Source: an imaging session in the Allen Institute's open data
# A motor cortex neuron with two ways to fire, and rewards won without measurable learning

For 22 minutes, one neuron in a mouse's motor cortex controlled a water spout. The more active the cell was, the faster the spout approached. This arrangement usually teaches a mouse to drive the cell harder within minutes. Here the cell grew no more active during trials, and the session shows instead what already governed it.

The neuron belonged to a small group that burst together before the task began. Another cell, called here the leader, usually fired about 70 milliseconds ahead of it. When the mouse failed for several trials in a row, the leader kept bursting at its normal rate, but the controlling neuron seldom followed. Just after a drink the arrangement was reversed: the leader was nearly silent, and on about a third of rewarded trials the controlling neuron burst without it, at a moment when firing could earn nothing.

## The circuit and the experiment

Layer 2/3 of motor cortex is a recurrent network. It combines sensory, thalamic and frontal input and feeds the deeper cells that project to the brainstem and spinal cord. A brain-computer interface makes one of its cells, the conditioned neuron, directly responsible for reward. In published work with this task, that neuron's activity roughly doubled within 40 trials while most neighbours changed little (Daie and colleagues, bioRxiv, 2026).

The mouse was a head-fixed, water-restricted female, nine months old. Cells 150 micrometres deep in primary motor cortex were imaged 58 times a second. She carried the Ai230 transgene, which encodes the calcium indicator XCaMP-G and a light-gated channel that was not used here. The records do not say which cell types expressed it, or how much training she had had. The experimenter outlined 34 regions. One largely repeated the conditioned neuron, leaving 33 presumed cells.

After 104 seconds of rest came 113 trials. A tone opened each, and the neuron had 10 seconds to bring the spout 7 millimetres closer. On 88 trials it succeeded and a lick released water. These are hits, and the other 25 are misses. After a hit, the next trial waited at least three seconds and until the neuron was briefly quiet.

Activity is given as a percentage of each cell's baseline fluorescence. A burst is a rise of about 50% or more within a third of a second, presumably several spikes. Background means the glow shared by the quietest cells, probably from surrounding axons and dendrites. The spout's control signal tied imaging to behaviour to within a few tens of milliseconds. All measurements below come from this one session.

## The conditioned neuron follows a leader

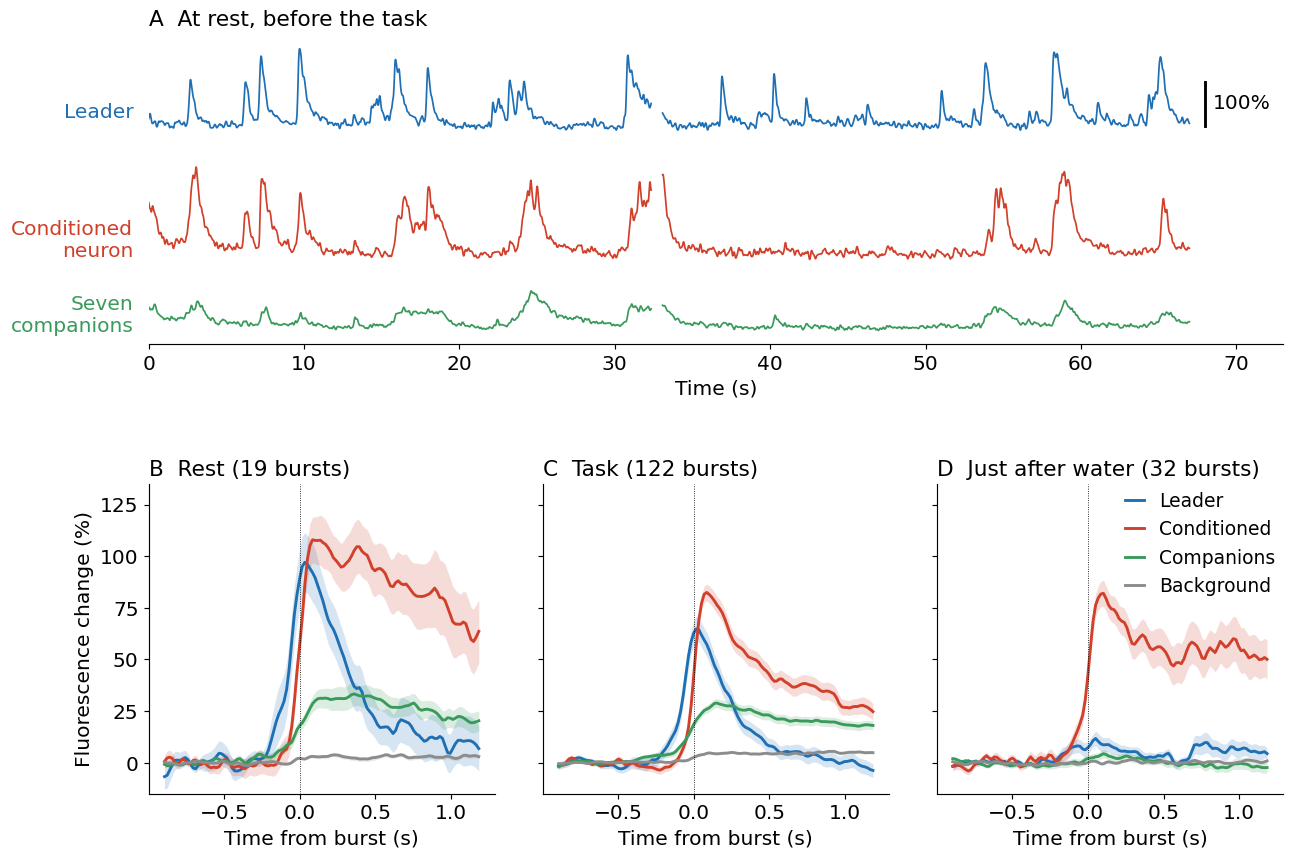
At rest, the conditioned neuron rarely started a burst on its own (panels A and B). Of 19 bursts that arose from a quiet level, 16 came within half a second of a burst in the leader, where chance would give about six. Seven companion cells joined in, rising by 29% on average while the background rose by 3%.

The same group appeared in the task (panel C). Apart from the seconds just after water, the leader accompanied 85 of 122 such bursts. That is 70%, against 23% by chance. The leader rose first in 78 of the 85, and the median lead was 69 milliseconds, close to the 77 seen at rest. The cells that joined a burst in the task were largely those that had joined at rest (correlation across cells, 0.82). One companion became much more involved, joining about a third of the bursts at rest but four fifths in the task. It was the leader's only rival, rising before the conditioned neuron two times in three.

The leader had a distinctive style. Its 317 bursts during the task nearly doubled its fluorescence, lasted only 0.27 seconds at half height, and came at irregular intervals. The conditioned neuron and the companions often stayed raised for a second or more afterwards. The leader and the conditioned neuron shared no frame-to-frame noise, so they were not one cell seen twice.

Leading does not mean driving. The delay was long and variable for a single synapse, with the middle half of values between 34 and 154 milliseconds, although calcium signals blur spike timing. More probably, a common input reaches the leader first, and recurrent excitation or a continuing movement sustains the others. My guess is that the leader marks the start of small body movements. Movement signals are widespread in the mouse brain (Wang and colleagues, Nature Neuroscience, 2025), but no video was available to test this.

## After water, the same neuron fires without its leader

In the three seconds or so after water, the conditioned neuron produced 32 further bursts, spread over 30 trials (panel D above). They were as large as its other task bursts, averaging 62% against 59%. Yet the leader accompanied only three, and the companions rose by 3% instead of 24%. Once the changes that follow every drink are discounted, the pattern across cells was a faint echo of the resting one (correlation, about 0.4).

A second cell hidden in the same outline could produce this result. However, the overlapping region that also caught the conditioned neuron saw both kinds of burst in about the same proportion, roughly half. That favours a single source. The background rose by less than 1%.

The simplest reading is that the neuron has at least two sources of drive. One recruits it with the leader's group, and the other arrives as drinking ends. Alternatively, one input may reach the whole group while drinking holds the other members down. Either way, the neuron's partners at one moment were a poor guide to its partners a few seconds later.

## Reward did not make the neuron more active during trials

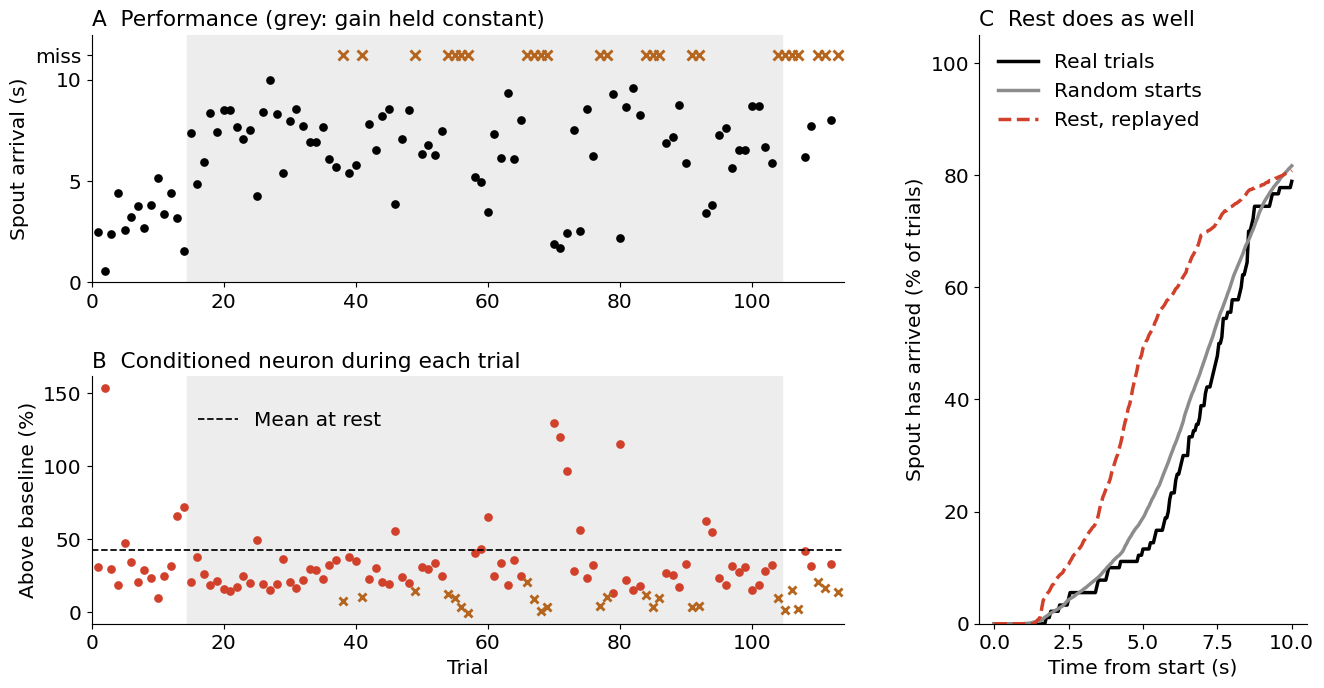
The experimenter made the task harder three times by lowering the gain between fluorescence and spout speed. From trial 15 to trial 104 the gain was constant (panel A). The three successive sets of 30 trials yielded 28, 21 and 22 hits. The conditioned neuron's activity during trials showed no trend (rank correlation, −0.04; panel B). Its activity in the last second before success crept upward, but not reliably (p = 0.09).

Nor did the neuron time its activity to the trial. The mouse succeeded on 79% of these trials. Replaying the same recording through the spout's rule from random starting times gives 82%. Replaying the rest period gives 81%, with faster arrivals: a median of 5.1 seconds against 7.6 (panel C). The neuron burst 16 times a minute at rest and 8 times a minute during trials. The resting sample is short, though, and the cell may have been chosen because it was lively just then.

The rule offers a likely explanation. The threshold for moving the spout lay below the neuron's quiet fluorescence, so the spout crept about 4 of its 7 millimetres even without bursts. The final second supplied only a fifth of the travel, whereas in the published experiments it supplied most. Water thus followed a slow accumulation, with little to single out any one burst for credit. One session cannot show that this prevented learning. It does show that a high success rate need not mean control.

## During misses, the leader fires but the neuron seldom follows

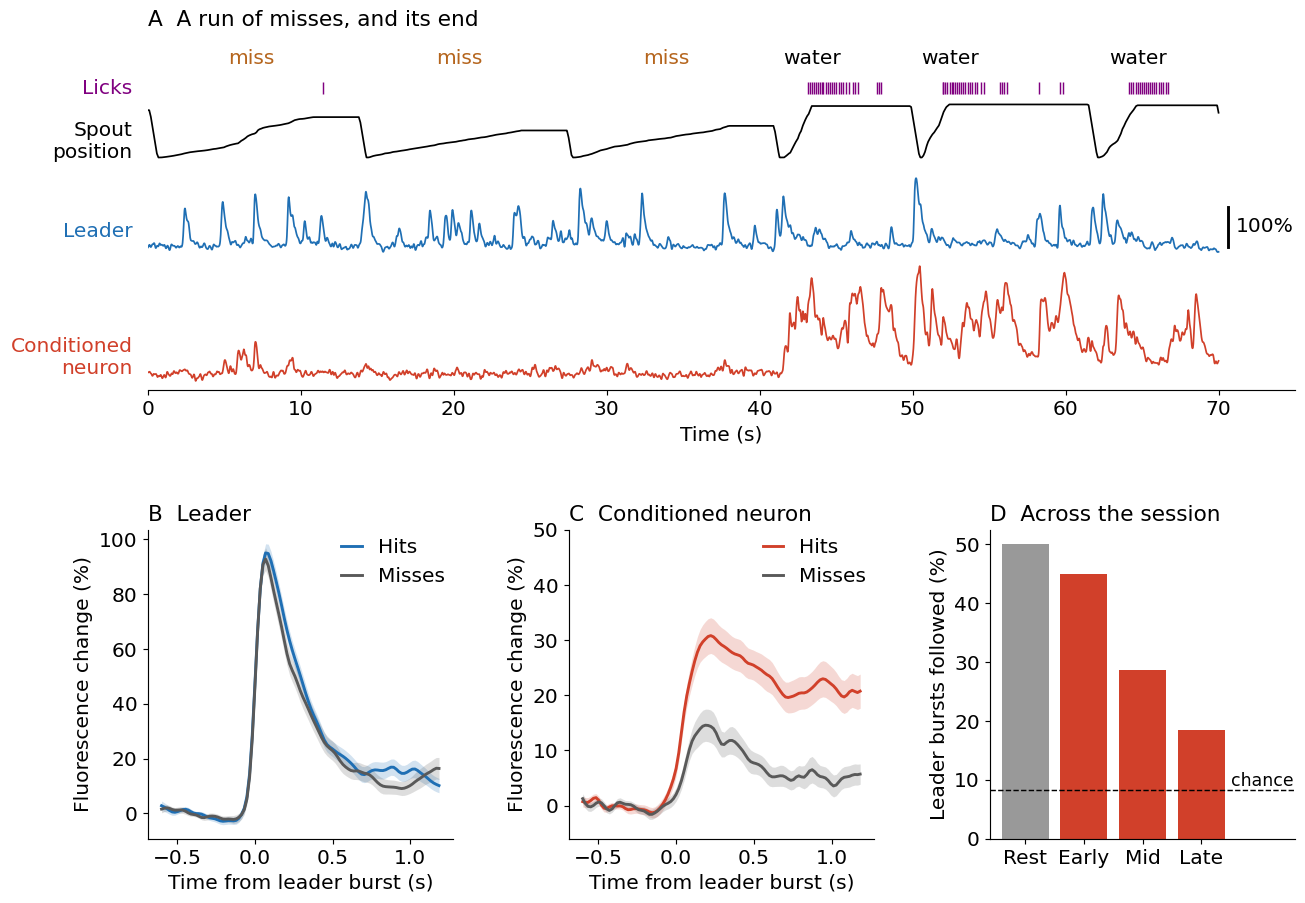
Misses came in runs of up to four. Once they had begun, and at constant gain, a miss followed 56% of misses but only 17% of hits (p = 0.005 against shuffled order). Panel A shows one such run and its abrupt end.

The circuit had not simply gone quiet. While the spout approached, the leader burst 20 times a minute on hits and 19 times a minute on misses, and its bursts were the same size (panel B). The background early in the trial was also the same. What differed was the sequel. A rise of more than 30% in the conditioned neuron followed 36% of leader bursts on hits but only 9% on misses, about the chance level. A small average response survived (panel C).

Part of this is circular, because a miss is by definition a trial with too little activity in that neuron. The unchanged leader is the firmer result. The companions' response to a leader burst fell from 23% to 16%, a marginal difference given that misses came later in the session (p = 0.07). The brain sat slightly differently on misses, perhaps reflecting posture, but the conditioned neuron's failure to follow persisted at matched positions.

The neuron also followed less often as time passed. It followed 50% of leader bursts at rest, then 45%, 29% and 19% across the three sets of constant-gain trials (panel D). Part of that decline reflects the arrival of misses. Among hits alone it came mainly in the last set and was uncertain (p ≈ 0.1). The leader kept firing, at 13 to 17 bursts a minute. The conditioned neuron's bursts, those after water aside, became rarer but kept their size, and the leader still accompanied 70 to 80% of them. Nothing suggests that reward tightened the link.

A slowly changing state may decide whether a brief event spreads. Mice are known to move between engaged and disengaged states that track arousal and movement (Hulsey and colleagues, Cell Reports, 2024). Here such a state could act through local inhibition, or by deciding whether a twitch grows into a larger movement. Growing satiety could explain the decline. These are guesses, since no record of pupil or posture was available.

## During licking, the leader falls silent and other cells diverge

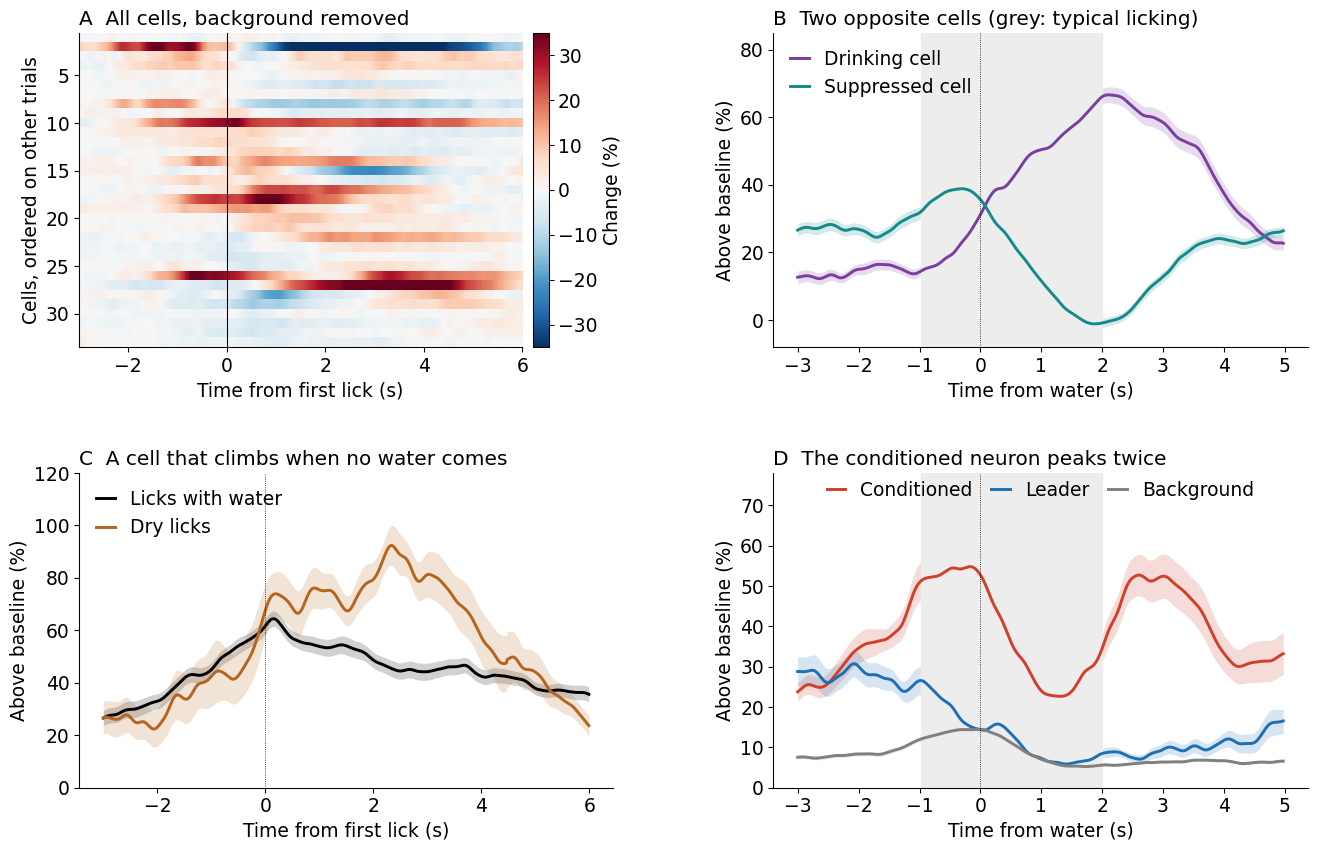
The mouse did not wait for the water. On 86 of 88 hits her tongue touched the spout before it arrived, typically a second early and with 1.7 millimetres to go. Licks registered only on contact, so this first lick partly marks the spout coming within reach. She licked about seven times a second and continued for two seconds after the water came.

Activity changed far more around licking than at the tone, which measurably excited no cell. Thirty of the 33 cells changed around the first lick by more than shifted timings would predict, and 23 peaked in the following second. Much of that was a shared swell of about 9% in the background. With it removed, 15 cells still changed by more than 10% (panel A). The order of peaks across cells repeated between alternate trials (rank correlation, 0.70).

The leader and one companion were active before the first lick and then shut down. The leader burst only four times in 274 seconds of sustained licking, a twentyfold drop from its rate during the approach. Other cells peaked about 0.8 seconds into the bout.

Two cells then moved in opposite directions (panel B). One climbed throughout drinking, gaining 49% of its baseline, and peaked later when the bout ran longer (rank correlation, 0.47). The other, normally active all the time, lost 26%. Its trough came about two seconds after water regardless of how long the mouse licked. The first seems to track the ongoing action, while the second behaves like a cell given a pulse of inhibition of fixed length.

Licking shifted the brain by about 2 micrometres, and tissue position could account for a median of 10% of a cell's slow variation. It does not explain these two cells, whose opposite changes persisted at matched positions.

On 11 misses the mouse licked at a spout that gave nothing. The pattern across cells was much the same even when she would normally have been drinking (correlation, 0.76), so it probably reflects licking more than water. Two to three seconds into the bout, however, two of the companions stood out. They had risen from their earlier level by 56% and 41% on dry bouts, against 19% and 10% on rewarded ones (both p ≈ 0.001; panel C shows the first, more consistent cell). They could signal a missing reward. They could equally reflect the effort of reaching for a more distant spout.

## The neuron's second peak comes too late to earn water

The bursts after drinking helped give the conditioned neuron a double-humped average (panel D above). It stood at 54% in the last second before water, fell to 23% during drinking, and returned to 52% between two and three seconds after water. The first peak is partly guaranteed, since activity is what brings the spout. Nothing in the task demands the second. Activity rose again on 66 of 88 hits, though by more than 20% of baseline on only 36. The background did not share the rise, and it was absent at the end of dry bouts.

Overall, the neuron was about twice as active between trials after a hit as during the trials themselves, 49% against 22%. This cost the mouse time, because the next trial waited for the cell to settle. The wait exceeded a second after 24 rewards and lasted 24 seconds after the very first.

Unlike activity within trials, activity after water grew. Its median was 24%, 50% and 47% across the three constant-gain sets (rank correlation, 0.31; p = 0.03), although bursts followed no larger a share of drinks.

The second peak was largest when water ended a drought. Its median was 81% for the ten rewards that followed a miss and 29% for the 64 that followed a hit (p = 0.004). It also foretold the next trial. The spout then arrived in a median of 6.7 seconds after larger peaks and 8.3 seconds after smaller ones (rank correlation, −0.49).

The peak tended to come later after longer bouts, typically 0.7 seconds after the last lick. It may accompany swallowing or a change of posture, or be a release from inhibition. Its size probably reflects an excitable state that outlasts a trial, since the neuron's level just before the next tone predicted arrival equally well. Surprise at the water is another possibility, but a run of misses can only end when the neuron becomes more active, and that alone could produce the difference.

## Most events come from a few cells

Even among these hand-picked cells, activity was very unequal. Counting transients that stood 40% above the background, five cells produced half of the 2,308 events. The median cell produced 1.4 a minute and the busiest about 15.

Fourteen cells were nearly silent by this measure, with no more than one event a minute. Their events typically reached 50% and lasted 0.65 seconds. Some 38% of them fell in the two seconds around the first lick, which made up only 15% of the session, although leftover background may inflate that share. None of these cells took part in more than 13% of lick bouts. Their smooth, repeatable average responses thus combined shared glow with an occasional real event. The input at the start of licking may tip a different few into bursting each time, while single spikes go unseen.

Four other cells behaved in the opposite way, wandering continuously above and below a raised level. They include the cell suppressed during drinking. Steadily firing interneurons would look like this, but no marker confirms it.

## What this suggests

The interface treated the conditioned neuron as an independent dial. In this mouse it behaved as a member of an existing group, easy to recruit on some runs of trials and hard on others, and able to fire largely without that group after drinking. Published work proposes that learning reroutes preparatory activity toward the conditioned neuron. Here a cell that fired just ahead of the neuron kept firing, yet the neuron followed it, if anything, less often. The activity that did grow came too late to earn water. Stimulating the leader with light during runs of hits and misses would show whether it drives its followers or only hears the same input first.

